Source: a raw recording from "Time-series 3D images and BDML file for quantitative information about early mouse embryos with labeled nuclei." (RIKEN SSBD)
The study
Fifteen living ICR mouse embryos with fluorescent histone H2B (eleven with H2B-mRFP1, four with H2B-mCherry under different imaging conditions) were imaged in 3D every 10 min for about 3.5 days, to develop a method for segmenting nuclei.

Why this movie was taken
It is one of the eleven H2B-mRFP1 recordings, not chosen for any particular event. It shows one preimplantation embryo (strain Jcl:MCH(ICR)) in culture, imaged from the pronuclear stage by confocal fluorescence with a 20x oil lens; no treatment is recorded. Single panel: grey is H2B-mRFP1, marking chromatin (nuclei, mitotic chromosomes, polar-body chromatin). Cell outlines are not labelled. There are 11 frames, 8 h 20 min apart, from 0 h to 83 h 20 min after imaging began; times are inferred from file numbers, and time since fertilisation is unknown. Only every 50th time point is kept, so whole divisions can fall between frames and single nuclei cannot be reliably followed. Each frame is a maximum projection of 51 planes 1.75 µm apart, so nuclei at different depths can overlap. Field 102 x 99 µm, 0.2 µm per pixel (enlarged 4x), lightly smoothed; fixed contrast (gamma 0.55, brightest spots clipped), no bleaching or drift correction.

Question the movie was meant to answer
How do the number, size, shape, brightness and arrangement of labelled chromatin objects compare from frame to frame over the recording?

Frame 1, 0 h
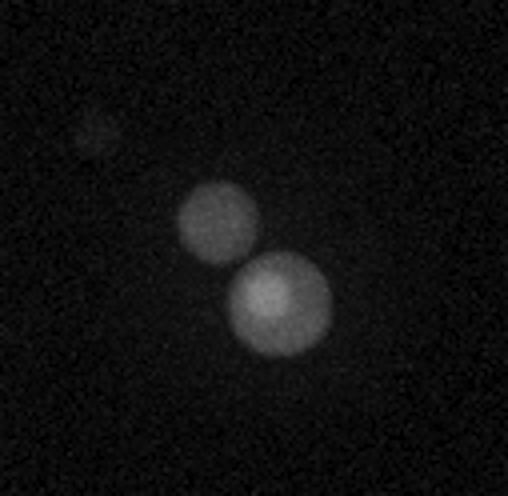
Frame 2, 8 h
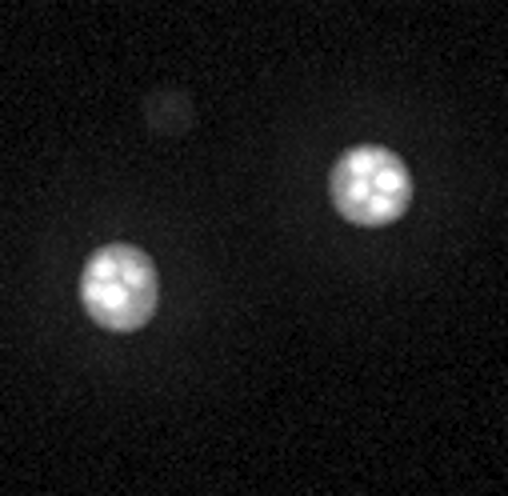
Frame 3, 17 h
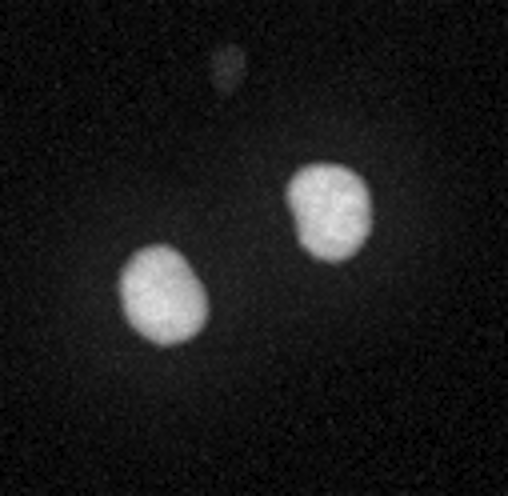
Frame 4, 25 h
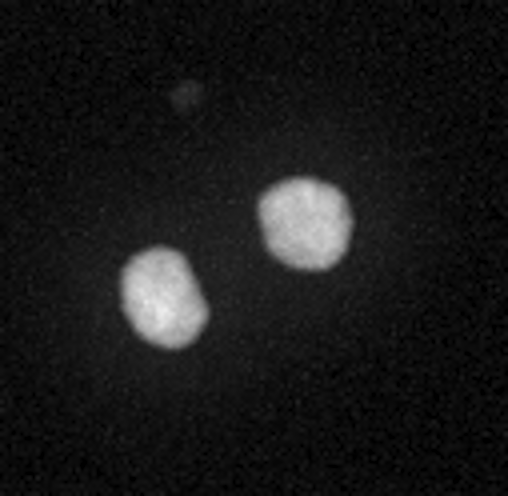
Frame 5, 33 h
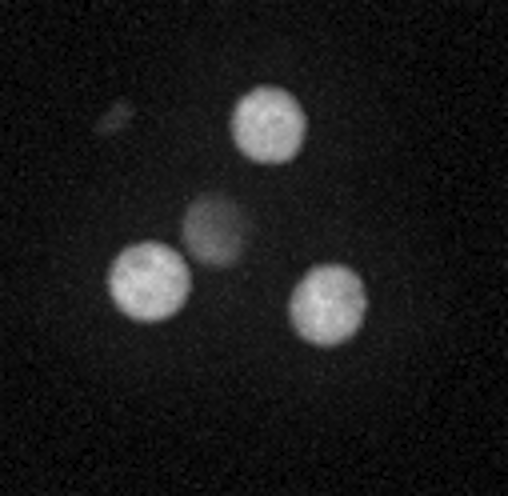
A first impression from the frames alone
Large H2B foci fill both sister nuclei early in the two-cell stage, then vanish within one frame interval. Seen: at 8 h each nucleus holds several rounded, saturated H2B-mRFP1 bodies of about 4-5 µm, similar in number and size in the two sisters. At 17 h the nuclei are larger, still bright and almost even. Known: typical chromocentres form only from the late two-cell stage, so solid foci that disappear earlier do not fit them well. Inference: surplus tagged H2B is held in nucleolus precursor bodies and later released, perhaps into replicating chromatin. The embryo would then be buffering histone in a nuclear store rather than only binding it to DNA. Overexpression of the tag could create or exaggerate the store.

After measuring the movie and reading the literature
Tagged histone briefly concentrates in round nuclear bodies
In both early two-cell mouse embryos that could be checked, a fluorescent histone was concentrated in small round bodies in all four nuclei, probably immature nucleoli, and by the next image about 8 hours later this pattern was almost gone.

What the claim needs and lacks comes first. Proof that the bright bodies are nucleolus precursor bodies (NPBs) needs DNA and NPM2 labels; proof of storage and release needs 3D stacks at 10 min and an mRNA dose series. None is in these files. Identity is therefore inferred, and the release mechanism is untested.

The bodies themselves are seen. At 8 h both sister nuclei contain round foci of about 3-4 um, some merged, at least 1.7-2 times the nucleoplasm; clipping makes this a lower bound. One frame later, focus excess has fallen from 14-20% to 0-1% of projected signal. The pattern repeats in embryo11: 2 of 2 testable embryos, 4 of 4 nuclei. Embryos 08 and 02 were in late mitosis at 8 h and could not be tested. Small residual or later patches of a few percent do occur, so 'largely lost' is fairer than 'vanish'.

A related feature appears earlier. In 4 of 4 embryos the larger pronucleus contains one bright body about 9 um across, unclipped, with the flat-topped profile of a solid sphere; a simulated shell gave a bright rim instead. Most normal pronuclei contain one large NPB. Against this, the smaller pronucleus shows only weak enrichment in three embryos and none in the main one, although it should also have an NPB. Enrichment is thus not a fixed property of every NPB.

For the two-cell foci, size agrees with published early two-cell NPBs, about 3.8 um. Shape is less telling than I first thought: with stronger optical blur, a small chromatin ring also looks centre-peaked in projection. Rings are common at this stage, so they remain the main rival. Compact chromocentres fit poorly, because they increase later. Later nuclei show dark round areas by eye, suggestive of nucleolar exclusion but not measured reliably.

Could processing have made it? Projection and upsampling can merge foci, hide dark centres and prevent any measure of total protein; clipping exaggerates contrast. They do not produce bright foci in one stage and even nuclei in the next in two embryos.

Nucleoplasm stays about level as nuclei grow, which fits release but equally continuing synthesis. Signal rises 4-6 fold from 0 to 8 h, so tag overload is a simple cause.

The likely source paper, PMC7575569, does not describe this in the passages read. The nearest known result opened is transient nucleolar sequestration of overexpressed H2B in cancer cells (PMC6165600). What may be new is only the setting: probable NPBs in pronuclei and early two-cell nuclei, lost during the two-cell stage. It is chiefly a caution for users of H2B reporters, with a testable idea attached.

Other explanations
1. Perinucleolar heterochromatin rings or compact patches, for the two-cell foci (about 20%). For: 58% of early two-cell NPBs carry pericentromeric rims, and my extended simulation shows that with 2 um lateral blur a 3 um ring is also centre-peaked in projection, so the foci's profile does not exclude it; the exact blur is unknown. Against: condensed patches are only 5% in early two-cell and increase later, opposite to this time course; the 9 um pronuclear body has no rim.
2. Incompletely decondensed chromosomes after first mitosis (about 8%). For: siblings are in late mitosis at 8 h. Against: nuclei already round and 16 um across; a bright body also exists before that mitosis.
3. Imaging or display artefact (about 2-3%). Clipping exaggerates contrast and projection merges foci, but unclipped foci and the unclipped pronuclear body remain in more than one embryo.
4. Fate of the signal: release, degradation, dilution by growth, or NPB maturation. Projected nucleoplasm is about flat (p25 0.60 to 0.55; 0.49 to 0.52) while area rises about 30%; that fits release, but equally new synthesis. Not separable here.
5. Physiological store versus tag overload: not separable here.

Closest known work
Nearest: PMC6165600 (opened in passages). Overexpressed H2B-ECFP is sequestered in nucleoli of about 40% of DLD1 cancer cells; the fraction with nucleolar signal falls from about 35% at 24 h to 5% at 72 h; endogenous H2B is also seen there; authors suggest nucleolin/nucleophosmin chaperone out excess histone. Same: transient nucleolar tagged H2B. Differs: somatic cells, mature nucleoli, rRNA dependence. Left as new: the probable occurrence in NPBs of pronuclei and early two-cell mouse nuclei, and its stage-linked loss in 2 of 2 testable embryos. It cites Musinova 2011 (not opened).
PMC3517311 (opened in passages): NPB number and size and DNA-FISH in two-cell embryos; no tagged H2B in the passages read.
PMC6101414 (opened in passages): EGFP-NPM2 with H2B-mCherry in zygotes; H2B used as chromosome marker.
PMC5440048 (opened in passages): eGFP-H2B mRNA in zygotes with nucleoli marked; no enrichment statement found, figure not viewable, so it may already show or contradict this.
PMC11065130, PMC7348780 (reviews, opened in passages): NPBs ringed by pericentromeric heterochromatin, chromocentres from late two-cell.
PMC8194155 (opened in passages): H2B-mCherry FRAP, early/late two-cell; no NPB passage returned.
PMC10058107 (abstract only): H3-H4 reservoirs in fly embryos via NASP.

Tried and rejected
Clipping as the cause (unclipped foci and pronuclear body persist). Thin shell for the 9 um pronuclear body (simulated profile wrong); the same rejection for small two-cell foci was withdrawn after simulating stronger blur. Bleaching as sole cause (projected sum rises). One-embryo oddity (repeats in embryo11). Nuclear totals as a test of release (maximum projection and clipping do not conserve signal). A max/min contrast screen across frames: missed the visible foci and its minima include nuclear edges, so it supports neither absence of later foci nor dark nucleoli. Ten literature searches did not find tagged H2B in mouse NPBs described; open papers only.

